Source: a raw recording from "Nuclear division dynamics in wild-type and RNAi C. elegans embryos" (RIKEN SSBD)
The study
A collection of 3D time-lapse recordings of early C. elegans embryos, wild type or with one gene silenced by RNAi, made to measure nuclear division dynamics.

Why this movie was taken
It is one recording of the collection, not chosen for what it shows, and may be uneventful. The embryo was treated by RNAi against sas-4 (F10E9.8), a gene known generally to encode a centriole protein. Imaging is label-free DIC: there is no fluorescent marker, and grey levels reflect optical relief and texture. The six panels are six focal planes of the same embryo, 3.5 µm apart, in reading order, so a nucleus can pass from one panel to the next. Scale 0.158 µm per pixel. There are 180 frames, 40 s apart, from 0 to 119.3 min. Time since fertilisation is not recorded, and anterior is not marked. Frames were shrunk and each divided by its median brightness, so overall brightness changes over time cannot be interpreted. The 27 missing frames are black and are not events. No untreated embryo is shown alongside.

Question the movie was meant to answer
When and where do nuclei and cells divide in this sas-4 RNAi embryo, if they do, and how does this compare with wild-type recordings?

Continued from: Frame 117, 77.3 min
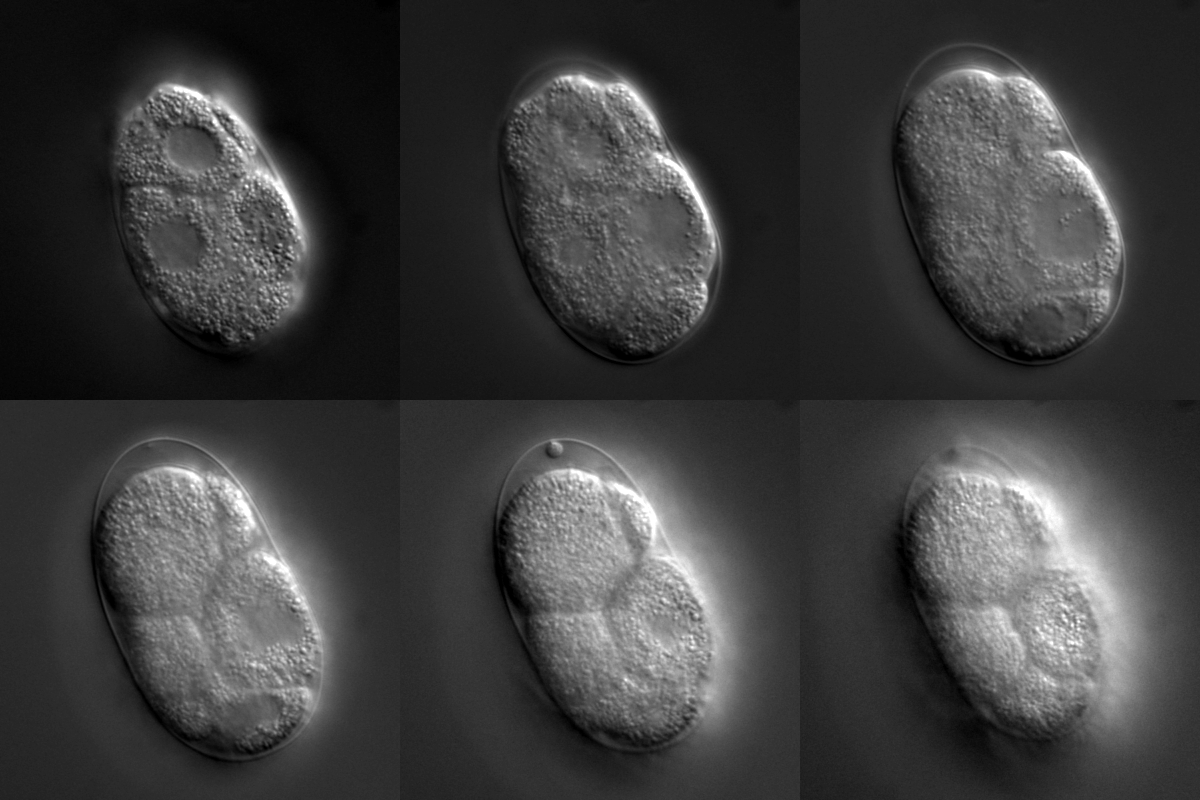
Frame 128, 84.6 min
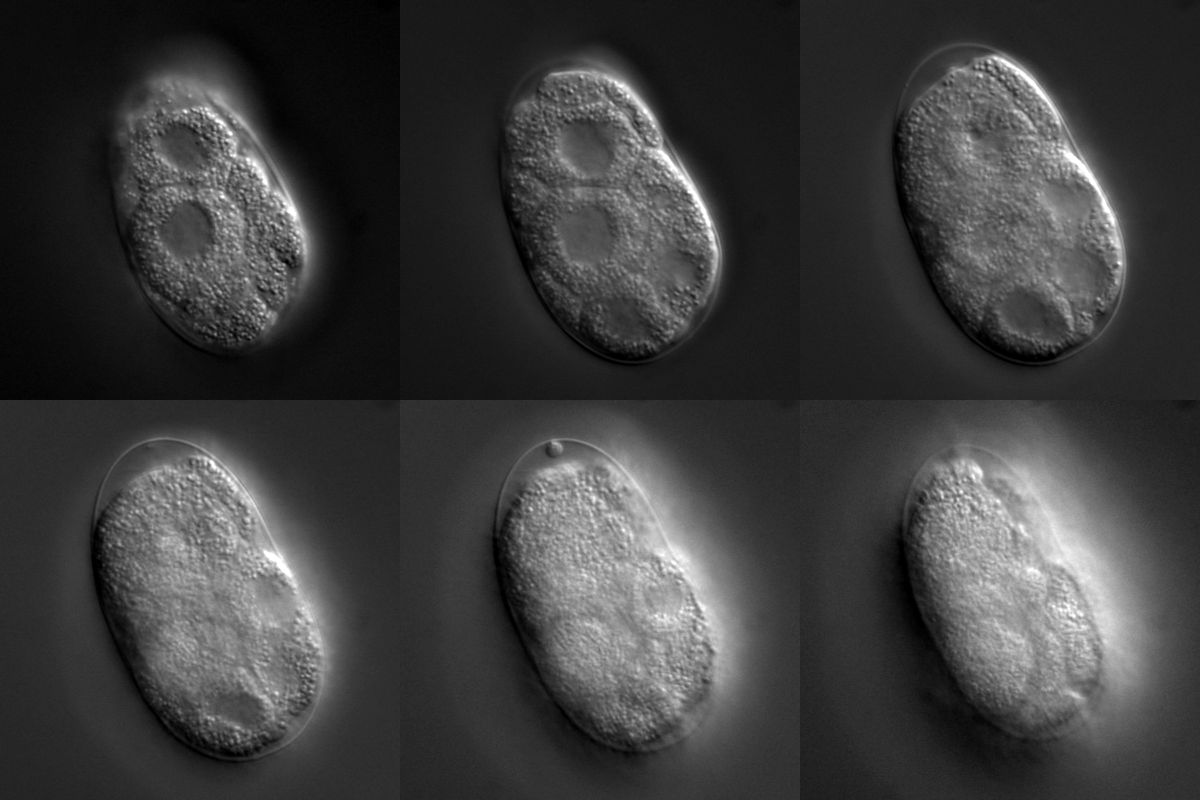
AB has passed through its predicted mitosis, the fourth since the two-cell stage, and for the first time is re-forming nuclei in separate places. Its large nucleus breaks down between 77.3 and 79.3 min, 20-25 minutes after the previous breakdown, so the cycle remains slow. Its clear zone already lies in two parts by about 79-81 min. Small blebs appear along AB's upper flank around 82-83.3 min, consistent with mitotic exit. Two smooth patches then sharpen along its flank, roughly 10 µm apart and spanning different planes; by 84.6 min the more anterior one has a compact outline in a deeper plane. Chromosomes were therefore probably spread apart this time, either by a late-recovered bipolar spindle or by a multipolar one. I see no convincing membrane between the patches, so AB may be becoming multinucleate rather than dividing.

The lateral cell's two daughters stay in interphase, their nuclei sharp and reaching deeper into the second plane on either side of a straight boundary. The posterior cell's nucleus rounds up, sharpens and enlarges, with still no sister visible, further supporting failed division.

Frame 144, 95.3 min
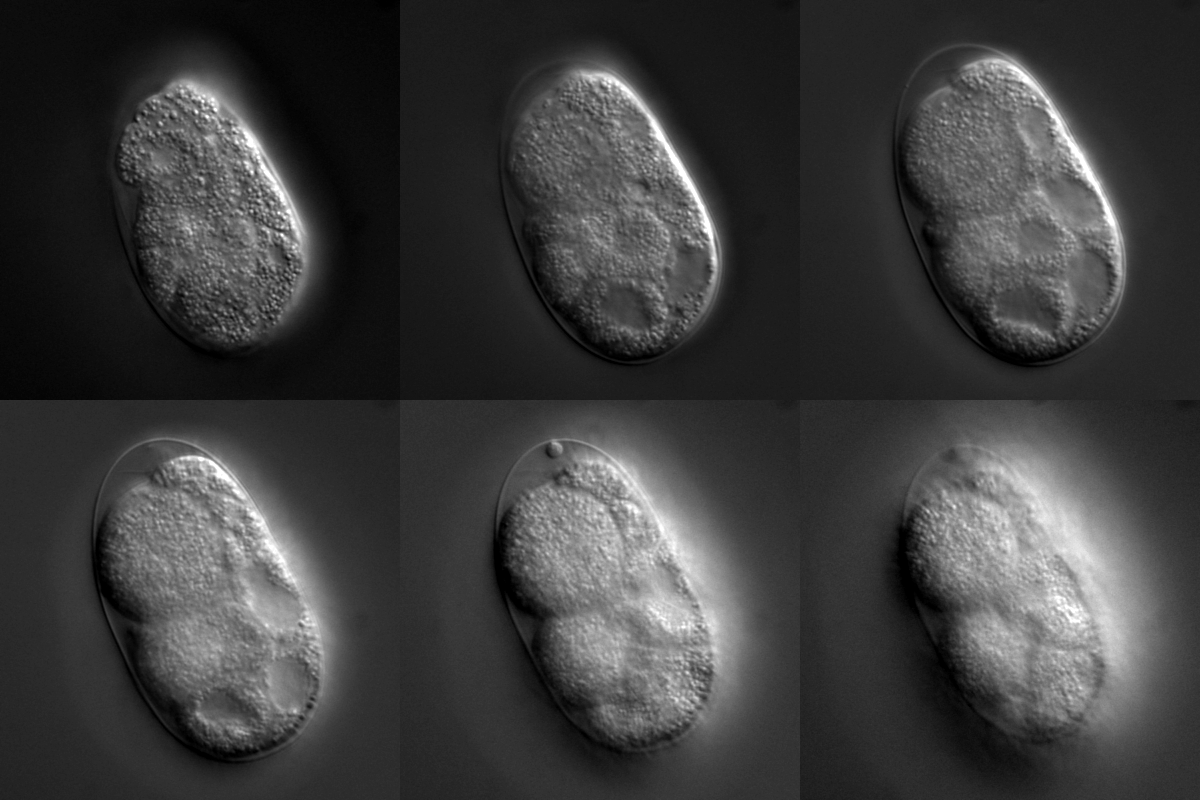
The lateral cell's two daughters are entering mitosis one after the other, while AB keeps its nuclei in separate places. The anterior daughter loses its sharp nucleus by 88.0 min. Its sister's nucleus persists, shrinking and fading in the upper plane until about 92 min. This roughly four-minute lag resembles MS preceding E in wild type and supports separate cell cycles. Both cells then round up, with a deep notch between them by 95.3 min, further evidence that their cytokinesis was complete. Several clear patches lie in the upper planes, but I cannot tell spindle regions from re-forming daughter nuclei.

AB's smooth patches become two enlarged nuclei along its flank, with a third smooth zone toward the anterior. From about 92 min a transverse boundary appears across this flank in the deepest plane. My earlier preference for a multinucleate, undivided AB is therefore weaker: it may have partly or fully partitioned, perhaps after a multipolar mitosis. The posterior cell's nucleus stays distinct, so it again lags its neighbours.

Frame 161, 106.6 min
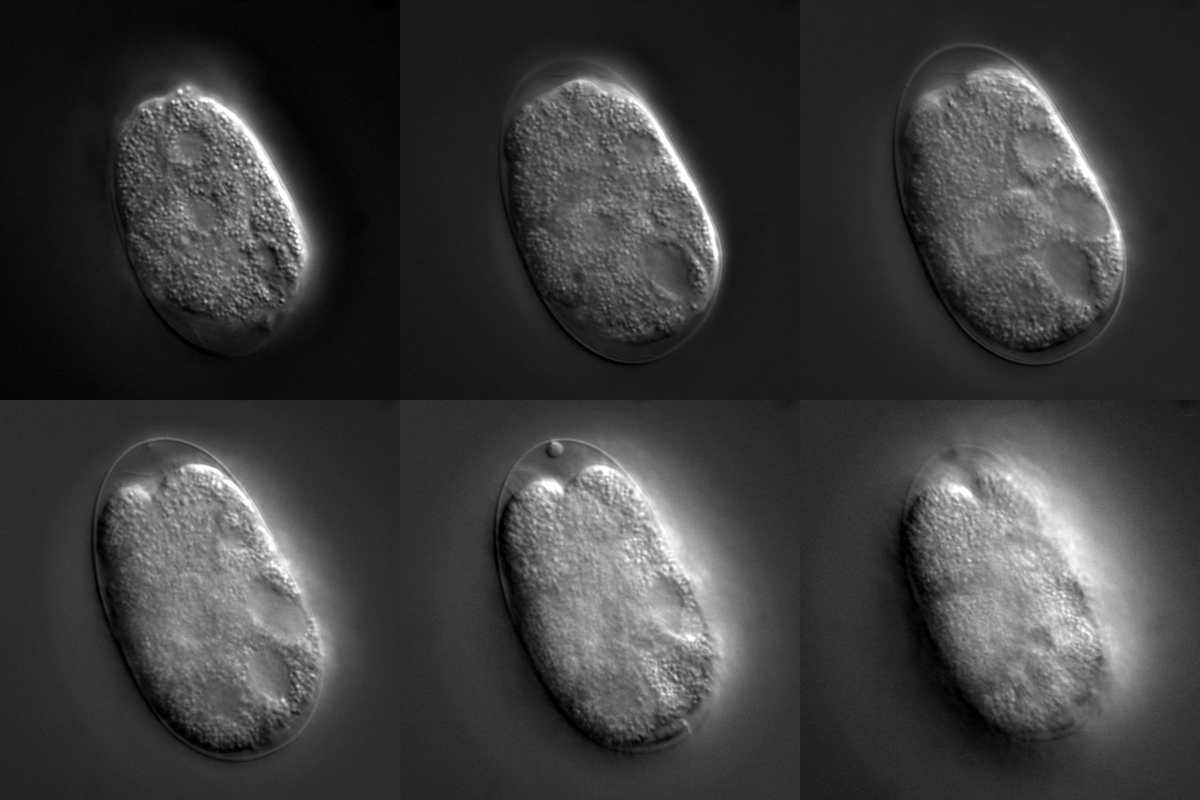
The lateral cell's two daughters leave mitosis with their chromosomes separated, while the posterior cell enters its own. By 99.3 min the deep notch between the daughters has flattened, as expected when mitotic cortical tension falls. Two nuclei sharpen near the upper surface, one anterior and one central, and each has a partner in the planes below: the anterior pair ends up about 9 µm apart across the embryo, the central pair about 5 µm apart and two planes different in depth. Four small nuclei where there were two fits bipolar division in both daughters, so spindle function in this lineage looks sustained. The pairing rests on position, and I cannot trace new membranes, so nuclear division is better supported than cytokinesis.

The posterior cell's nucleus is sharp at 97.3 min, blurs by 99.3 and is gone from the upper planes by 102.6. Its cortex then pulls away from the posterior shell in the upper planes, repeating its earlier mitotic contraction; no separated daughter nuclei are clear yet.

AB's two large flank nuclei persist nearly 28 minutes after its last breakdown, so its cycle is lengthening further. At 106.6 min a cleft indents the anterior end in the deeper planes, but its parent cells are uncertain.

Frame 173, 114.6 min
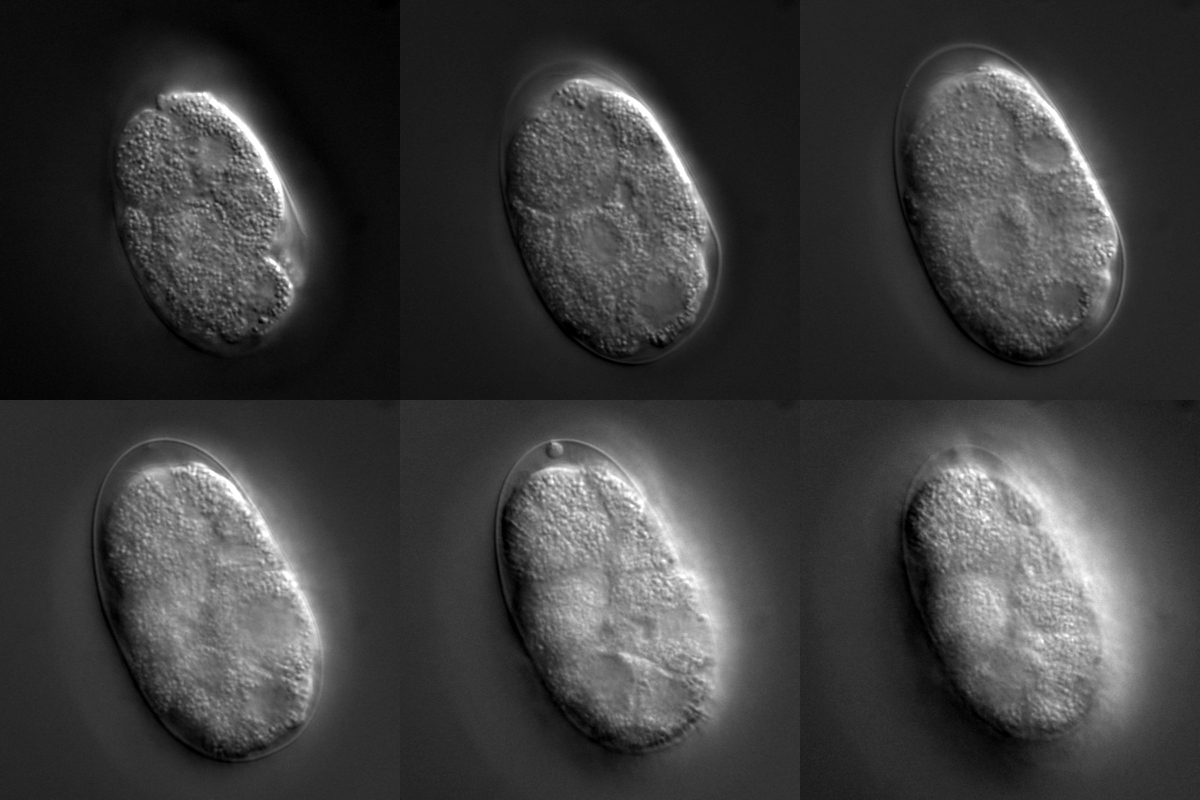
The embryo is becoming better partitioned, while AB's flank nuclei start to leave interphase again. The more central flank nucleus is sharp in the middle planes at 110.6 min and diffuse from about 113 min, roughly 30 minutes after AB's last breakdown. AB's cycle therefore seems to lengthen again. The posterior flank nucleus looks smaller but still outlined, and by 114.6 min a deep cleft isolates a lobe beside it. Its lag suggests separate cytoplasms, weakly favouring a partitioned AB.

The anterior cleft fills in by 112.0 min, either because a furrow regressed or because the daughters pressed together. By 114.6 min lengthwise and transverse boundaries cross in the deeper planes, favouring the second for at least some cells. A curved boundary also encloses a granular anterior cell with no visible nucleus: it may be in mitosis or have received no chromosomes.

The posterior cell blebs at 108-109.3 min, then refills the shell, consistent with mitotic exit. A smooth zone under a sharp arc nearby may be its re-forming nucleus, but I cannot identify a separate sister.

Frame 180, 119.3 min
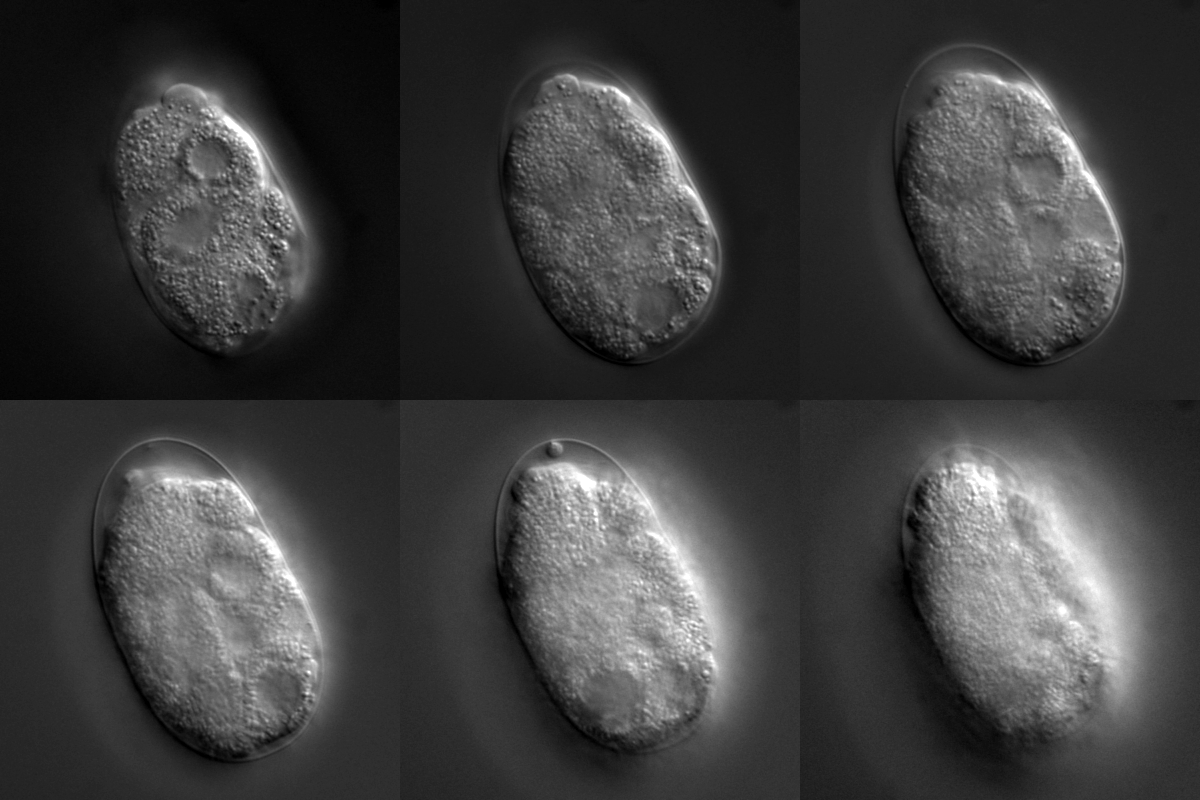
The embryo ends the recording with some cells rebuilding interphase nuclei while AB's flank stays contractile. In the upper plane, an anterior nucleus and a central one become sharper and larger by 118-119.3 min, as expected when lateral-cell descendants re-enter interphase. The posterior smooth zone stays single and deep, supporting nuclear re-formation in the posterior cell; a sharp disc nearer the surface is probably AB's posterior flank nucleus, which has moved posteriorly without breaking down.

AB's diffuse central flank zone gives way from about 117 min to two fainter smooth patches some 7 µm apart, and the deep cleft beside its posterior lobe breaks into small blebs, then largely flattens. This fits mitotic exit, perhaps with its chromosomes separated. A granule-poor bleb also swells at the anterior tip, its parent cell uncertain. The boundaries that crossed in the deepest planes fade, so some furrows may have regressed, although cells may simply have shifted.

Overall, a normal-looking first division is followed by repeated failures in AB and partial recovery in P1's descendants. With about eight nuclei visible, against dozens of cells at comparable times in published wild type, division has fallen far behind although mitotic cycles continue.

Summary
In the one-cell embryo, sperm-derived centrosomes draw the pronuclei together and build the first spindle. Here the pronuclei met by 2.0 min, lost their outlines at about 4.7 min, and the zygote divided unequally into AB and P1 by 10.0 min. This is expected if the sperm centrioles escaped depletion.

Defects appeared at the second mitosis (19-22 min). Both cells furrowed, but their furrows regressed by 33.3 min, leaving AB with one nucleus and P1 with two adjoining compartments. Each daughter probably inherited one centriole and formed a monopolar spindle, as two-cell embryos do when centrosome duplication is blocked by depleting zyg-1 [PMC13104992].

The mitotic clock kept running. AB broke down its envelope again at about 34, 56 and 79 min. Its cut near 49 min reversed; its cut from 62 min did not, and AB lost more than half its cross-section by 77 min without a matching separation of its chromosomes. Separate AB nuclei formed only from about 79-84 min. P1 placed nuclei far apart at 45 min but stayed binucleate until a wall formed at about 65 min. Its lateral part then divided by 73 min, and both lateral daughters separated nuclei by about 99 min, suggesting recovered bipolarity. The embryo ended at 119.3 min with about eight nuclei and uncertain partitions.

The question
The movie answers this partly. Division timing and place are clear for the zygote (4.7-10.0 min) and failed division is clear for AB (19.3-33.3 min; undivided again at 56.7 min). P1 also fails its first attempt, though weak bipolar separation is possible. Its nuclear separation (45.3 min), its partition (about 65 min) and the lateral cell's division (64-77.3 min) are well supported, though the anterior daughter lies in cytoplasm AB once occupied, so AB is not excluded as the source of its nucleus. After about 84 min nuclei can be followed, but membranes mostly cannot.

Against wild type, the first division and AB-before-P1 order look normal, whereas later divisions fail or fall behind. In one wild-type recording of this collection, two-cell nuclei became four about 15 minutes later. In two wild-type recordings, rough counts of smooth nuclei at about 70-80 min were 9 to 17, against 6 to 8 here; start stages differ. DIC does not resolve centrioles or poles, so the centriole explanation remains inferred.

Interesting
1. P1's descendants separate nuclei earlier than AB. Residual SAS-4 might have allowed centriole duplication there, or chance or acentriolar poles might explain it. The difference is fairly clear, its cause very uncertain, and this is one embryo. Imaging tubulin, histone and SAS-4 markers in many embryos, with graded depletion, would test it.

2. AB's breakdown intervals lengthen, roughly 14, 21, 23 and 33 min. Cycles also slow in wild type, but checkpoint delay or polyploidy could add to it. The trend is moderately certain, because breakdown times are approximate and the last uses one flank nucleus. Removing the checkpoint gene mdf-1 or mdf-2 and timing each phase with histone and envelope markers would separate these.

3. AB's cortex repeatedly cuts off cytoplasm without a visible nucleus. Two such cuts fuse back (by 33.3 and 56.7 min), while the third holds. Furrows may be placed by a single aster or cortical polarity, and lack a midzone to stabilise them; the third may have held because a neighbour's division walled off the same cytoplasm. The furrowing and regression are clear; the mechanism is a guess. Live myosin, membrane and midzone markers would test it.

